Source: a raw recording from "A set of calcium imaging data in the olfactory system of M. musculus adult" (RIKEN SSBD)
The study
In vivo two-photon GCaMP imaging of sensory neurons, their axon terminals in glomeruli, and mitral/tufted (M/T) cells, comparing activity during nasal airflow and during odors at several dilutions.

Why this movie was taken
It is one trial of a concentration series (octylamine and 'Pna', probably phenethylamine, each at 1:900 and 1:2700, plus a no-odor blank). Here a living, tracheotomized mouse receives octylamine 1:900 (inferred from 'Oca900') under artificial sniffing, one cycle per 0.6 s (inferred). GCaMP3 reports calcium in M/T cells, inferred to be dendrites in glomeruli. Both panels show the same 509 x 24 um strip, 0.66 um per pixel. Top: gray fluorescence, fixed contrast, lightly smoothed. Bottom: dF/F against the 48-53 s mean, 4 um blur, offset not subtracted: black no change, red +30%, yellow +80%, white +150% or more, blue -25%, cyan -50%. 207 frames, 0.106 s apart, each averaging 3 scans, cover 48.0 to 69.8 s of a 73 s recording. Odor timing was not recorded; onset near 55 s is only inferred. No motion or bleaching correction, so drift can mimic signal.

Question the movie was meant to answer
Does M/T cell fluorescence change during the octylamine trial, and if so where, when and in which direction, and does it follow the sniff cycle?

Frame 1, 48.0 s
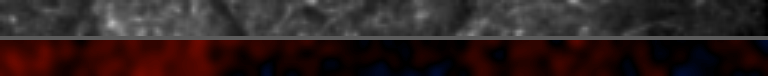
Mitral and tufted (M/T) cells are the output neurons of the olfactory bulb, and GCaMP3 reports calcium in what are probably their dendritic tufts. In the mouse bulb, each principal apical tuft usually enters one glomerulus, where sensory axons expressing the same odorant receptor release glutamate onto it. Periglomerular and granule cells inhibit M/T cells, so an odor can raise or lower their calcium. Nasal airflow alone can also drive them, since many sensory neurons are mechanosensitive. Here the tracheotomy separates breathing from nasal flow, and the artificial sniff sets the rhythm, so the trial asks what octylamine adds to an airflow-driven background.

The strip is long enough to cross several glomeruli, and its bright, mottled neuropil is broken by darker bands that may be boundaries or vessels. The network is probably in its pre-odor state but not uniform: the tufts in and beside the brightest neuropil, over roughly 140 µm, sit only about 5–10% above their own 48–53 s mean, while most others lie within a few percent of it. That regional rise could be one phase of an airflow-locked calcium wave, spontaneous activity or drift; a single frame cannot separate these, and only recurrence every 0.6 s would favor sniff coupling.

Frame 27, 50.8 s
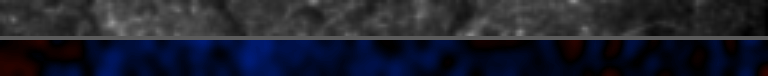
The M/T tufts rise and fall together once per sniff before the inferred odor onset, so this network already has an airflow-paced calcium background. Calcium peaks near 48.5, 49.1, 49.7 and 50.3 s, a 0.6 s spacing that matches the artificial sniff. The swing is largest in the brightest neuropil, from roughly 8% below to 10% above the reference mean, and smaller in the central and near-end tufts. It almost disappears in the neuropil beyond the dark band past mid-strip and in the dim far end, so either airflow drive or signal strength differs between territories. At 50.8 s the coupled tufts are simply in a trough.

The repeated reversals rule out steady drift or bleaching as the explanation. Airflow is probably driving receptor axons of many glomeruli together; respiration-locked bulb activity comes mainly from mechanosensitive receptor neurons in other work [PMC8007577], with inhibition and GCaMP3 decay shaping the falls. The tissue shifts sideways by less than 0.1 µm with this rhythm, which makes in-plane movement an unlikely cause, though focus movement could contribute. No odor response is evident.

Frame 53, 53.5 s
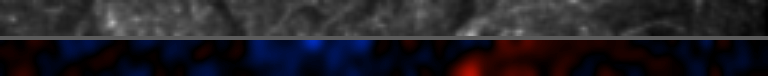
The M/T tufts keep pulsing with each sniff before the inferred odor onset, and the coupled glomerular territories stay in step. Peaks recur near 51.0, 51.5, 52.1, 52.7 and 53.3 s with troughs between, and the near-end, bright and central territories peak within about 0.02 s of one another. A common airflow drive, delivered at almost the same moment to many glomeruli, is the simplest explanation. At 53.5 s these tufts are falling from the 53.3 s peak; the central ones are already slightly low.

The territory beyond the dark band follows this rhythm only weakly. It instead creeps up from about 52 s to sit roughly 2–5% above its reference mean, with a spot at the band's edge that brightens a little more. Spontaneous activity could do this, but a sharp boundary makes slight tissue or focus movement a plausible alternative. No sustained odor-like change appears.

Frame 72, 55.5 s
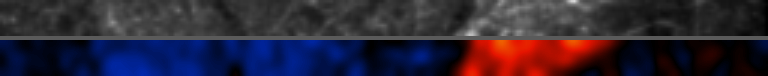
The M/T tufts of one glomerular territory, just beyond the dark band past mid-strip, have broken away from the shared rhythm, in what is probably the first odor response. Their calcium was within about 5% of the reference mean at 55.2 s and back at it by 55.4 s, then reached about 15–35% by 55.5 s, a step made within a single 0.1 s interval. The responding neuropil spans roughly 90–100 µm with sharp edges, as expected for one glomerulus whose receptor axons are driving its tufts. Its fine structures brighten in place, so tissue movement is an unlikely cause. The timing fits the inferred onset near 55 s, but one frame cannot show whether the rise will last or recur; this territory had already touched about 10% for a moment at 54.6 s.

Before this, most tufts went on alternating between raised (53.8, 54.6 s) and lowered (54.1, 54.9 s) states with the 0.6 s sniff. Most of the other territories are now about 8–11% low. That may be mostly the usual trough; odor-evoked lateral inhibition is possible but would need to outlast a sniff cycle.

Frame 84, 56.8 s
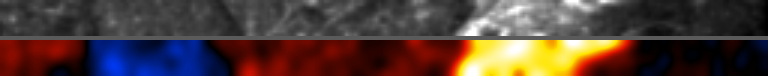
The M/T tufts now show two opposite, lasting odor responses in separate glomerular territories. The excited glomerulus jumps from about 15–35% to over 80% above its reference mean within 0.2 s, peaks near 120% at 56.2 s, and keeps the same sharp borders. Its calcium ripples strongly with the sniff, dipping to about 65% at 55.9 s and again at 56.6 s and recovering each time, as expected if each sniff renews receptor input before GCaMP3 signal can decay.

A second territory, roughly 85 µm wide and 150 µm away, stays about 10–15% low for over a second, two sniff cycles, while its neighbors recover. It also loses most of its sniff pulse, which shrinks from about ±8% to ±2%, so "mostly the usual trough" no longer fits it: octylamine is cancelling the airflow-evoked activity there. Inhibition from selective interneuron circuits could do this. Reduced excitatory input is at least as likely, because suppressed M/T glomeruli in other mouse recordings nearly always lost glutamate input too [PMC8059884]. The tufts between the two are instead raised about 5–20% by 56.4–56.8 s, peaking with the sniff, which argues against inhibition simply spreading with distance.

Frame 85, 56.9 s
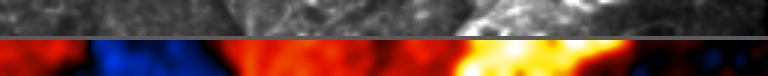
The M/T tufts on either side of the suppressed territory take a fast, shared upward step, while the suppressed tufts stay out of it. Within about 0.1 s, the roughly 150 µm between the suppressed and excited glomeruli climbs from about 5–15% to 20–40% above its reference mean, and the tufts at the near end of the strip go from about 13% to 20%. Fine processes brighten in place, so this is probably calcium entry rather than drift, most likely a volley of receptor input arriving with a sniff.

The rise exceeds the earlier airflow swings and already passes the peak of the sniff before, near 17%. Octylamine may therefore be adding weak drive here that builds from sniff to sniff, though the current pulse is still rising. The suppressed tufts remain about 5–15% low, with a sharp border against their rising neighbors, which strengthens the case for glomerulus-specific inhibition or loss of input. The excited glomerulus barely changes at about 100%, and the dim far end stays near baseline, so the volley is not uniform.

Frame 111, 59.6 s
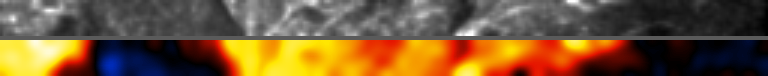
The octylamine response has spread from one glomerulus to several, with different dynamics in each. M/T tufts at the near end climb from about 20% to 95% above their reference mean by 59.0 s, then level off near 100%. Those between the suppressed and first-excited territories climb in sniff-sized steps, falling back at 57.3 s between two pulses and reaching sniff peaks of roughly 65–85% from 58.3 s. The climb spans several sniffs, so the "weak drive" I suggested here was really the start of a strong, delayed response, probably from receptors recruited as odor builds up in the mucus, or from slowly summating input.

The first-excited glomerulus meanwhile sags, its sniff peaks going from about 105% to 80% and its troughs to about 50%; 59.6 s is one of those troughs. Receptor adaptation or presynaptic inhibition from periglomerular cells could cause this. Its pulses now lead those of the central tufts by about 0.17 s of the 0.6 s cycle, so odor has given these glomeruli different sniff phases, probably through different receptor sensitivity and local inhibition. The suppressed tufts stay low through 57.9 s, then recover toward baseline as small sniff pulses return, leaving a low patch on their near-end side. Inhibition may be easing, but stray light from brighter neighbors could mask some of it.

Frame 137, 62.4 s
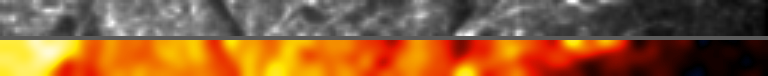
The M/T tufts of the suppressed glomerulus have reversed sign, from inhibition to excitation, and they do it sniff by sniff. Their calcium pulses reach about 12% above the reference mean near 60.0 s, 24% at 60.6 s, 34% at 61.1 s and 55% at 61.7 s, and hold there at 62.4 s, with a trough after each. Fine puncta brighten within the territory, so stray light from its neighbors cannot explain this. The climb starts before the far-end event described next and steepens just after it, so receptor drive outweighing inhibition and release at odor offset may both contribute.

A ring-shaped group of processes about 30 µm across in the dim far end fires one brief burst, up to about 20% at 61.5 s, and is back near baseline by 62.4 s. The other odor trials show a similar burst about 6 s after their first response, so it may mark the end of odor delivery, either as an off response or as an effect of the flow switching.

The first-excited glomerulus still pulses to about 60–80% at 60.5–61.0 s, then loses height, to about 50% by 62.2 s. The central tufts hold sniff peaks near 90% until 61.3 s and then decline too, to about 60%. Near-end tufts stay near 100%, so the network is not simply shutting off together.

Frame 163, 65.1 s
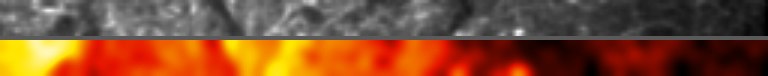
The M/T tufts of the first-excited glomerulus lose nearly all of their odor response while the other responding glomeruli stay active. Calcium across most of that territory falls from about 25–60% above the reference mean to roughly 5–20% by 63.3 s, then stays low apart from a small rise at 64.7 s. Its sniff pulses shrink along with it, from about ±15% during the plateau to ±2%, so its rhythmic input has largely stopped. Coming within two seconds of the 61.5 s far-end burst, this fits odor offset better than gradual receptor adaptation alone, though the offset was not recorded and inhibition could also end the drive. One punctum inside stays about 35–50% high, perhaps a separately active process, though a focus shift is possible.

The central tufts pass through a low stretch around 62.5–62.9 s, when their sniff peaks are near 60%, and regain peaks of 80–90% by 64.3 s. The formerly suppressed tufts pulse between about 35% and 65% and peak roughly 0.14 s before the central ones. That lead explains why they can be low while the central tufts are high. Both still pulse about twice as strongly as with airflow alone in the blank trial, which favors continuing drive, perhaps from lingering odor, over a brief rebound. Near-end tufts remain highest, so any odor offset would have to act very unequally.

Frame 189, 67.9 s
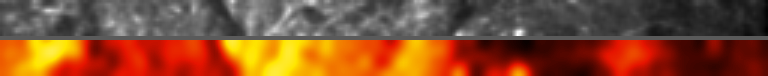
The M/T responses are now fading glomerulus by glomerulus, while one small group of tufts becomes more active. In the formerly suppressed glomerulus, successive sniff peaks fall from about 54% above the reference mean to 33%, and the troughs from about 30% to 15%. This late excitation is losing drive from sniff to sniff. Near-end tufts also decline steadily, from about 90% to 65%, and the tufts nearest the end of the strip fade first.

The central tufts hold out longest. Their sniff peaks stay near 85% until 66.6 s and ease to roughly 70% by 67.8 s, with a trough after each, so their input is still being renewed. The first-excited glomerulus stays near baseline and does not join them, which suggests its drive has stopped or is being held off by inhibition.

At its far edge, a patch about 40 µm wide climbs from roughly 15% to 30%, and the dim far end creeps up slightly as well. A slowly recruited glomerulus or release from inhibition could explain this; focus drift remains possible in such dim tissue.

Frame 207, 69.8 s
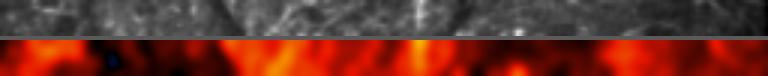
The M/T tufts of the responding glomeruli lose drive unevenly, while what remains still pulses. Near-end tufts fall from about 50–85% above the reference mean to 15–45%. Central tufts decline less: their sniff peaks go from about 70% to 55%, with the final 20–50% caught on a falling phase. In the formerly suppressed glomerulus sniff peaks drop to about 16%, and its swing is back to roughly the ±7% seen before the odor, so its late excitation has almost ended and mainly the airflow rhythm is left. Odor clearance, adaptation or returning inhibition could explain this.

Central tufts peak at 67.8, 68.4, 69.0 and 69.6 s with troughs between, exactly the 0.6 s sniff spacing, so airflow probably still renews their input up to the end. The lone punctum pulses in step, so sniff-linked tissue movement may contribute. One narrow central process pulses between about 45% and 80%, higher than the tufts beside it, perhaps a dendrite with stronger drive.

The far-edge patch holds at about 30%, so bleaching does not explain the fading elsewhere. Overall, octylamine probably drove glomerulus-specific excitation and suppression whose sign, timing and sniff phase differed, layered on airflow-linked activity; without recorded odor timing, on and off responses cannot be firmly separated.

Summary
Mitral/tufted (M/T) tufts receive receptor-axon glutamate in glomeruli, while local interneurons can inhibit them. From 48.0 to 55 s, their GCaMP3 signal pulsed every 0.6 s, in step across most of the strip and by up to about ±8%, a background probably driven by airflow. At 55.5 s one territory, about 90–100 µm wide and probably one glomerulus, broke away, peaking near 120% over its reference mean at 56.2 s. A second territory, about 85 µm wide, stayed 10–15% low until about 58 s and lost most of its sniff pulse, consistent with inhibition or lost receptor drive. Between and beside them, tufts stepped up at 56.9 s; central tufts reached sniff peaks of 65–85% from 58.3 s and near-end tufts about 100% by 59.6 s. The suppressed territory rose above its mean from about 60 s, pulsing to 55–65% from 61.7 s. A brief far-end burst at 61.5 s may mark odor offset. The first-excited territory was nearly back to baseline by 63.3 s, while its neighbors remained active to 65.1 s and beyond. By 69.8 s most responses had weakened, but central tufts and a far-edge patch stayed raised.

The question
Largely yes. M/T fluorescence clearly changes: one territory rises from 55.5 s, another is suppressed from 55.5 to about 58 s and later rises, and others rise from about 56.5 s. The blank trial shows the same airflow pulses but no comparable excitation or loss of pulse, and octylamine at 1:2700 repeats the first excitation and the suppression. This makes octylamine the likely cause, although odor timing was not recorded and each condition is one trial. The signal does follow the sniff period: pulses recur every 0.6 s from the first seconds to the last peak at 69.6 s. Before odor the coupled territories peak together; during it the first-excited territory leads the central tufts by about 0.17 s. In-plane tissue movement at this rhythm is under 0.1 µm and cannot explain such phase differences. No sniff trace is available, so the absolute phase within the sniff is unknown, and focus movement is not excluded.

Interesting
1. One glomerular territory switched from suppression (55.5 to about 58 s) to excitation (from about 60 s). Here the rise began before the likely offset near 61.5 s and steepened after it; at 1:2700 it came almost entirely after the likely offset. Slow receptor recruitment and release at offset may both act. The reversal is clear; its cause is not. Varying odor duration, with recorded valve timing and imaging of receptor axons, would separate these.

2. The first-excited territory lost its response by 63.3 s, while central and near-end tufts, recruited later, persisted and kept pulsing. Odor offset with unequal clearance, adaptation or presynaptic inhibition could explain this. I am confident of the order, but not of the mechanism. Imaging receptor-axon calcium while blocking GABA-B receptors would test presynaptic inhibition.

3. The suppressed territory had the largest airflow pulses before odor, and octylamine flattened them from about ±8% to ±2%. Octylamine therefore appears to suppress airflow-evoked activity there, perhaps improving contrast with odor-driven glomeruli. Whether inhibition or lost excitation does it is open; in other mouse recordings, suppressed M/T glomeruli nearly always lost glutamate input as well [PMC8059884]. Repeating the odor with and without nasal airflow, while imaging glutamate, would test this.

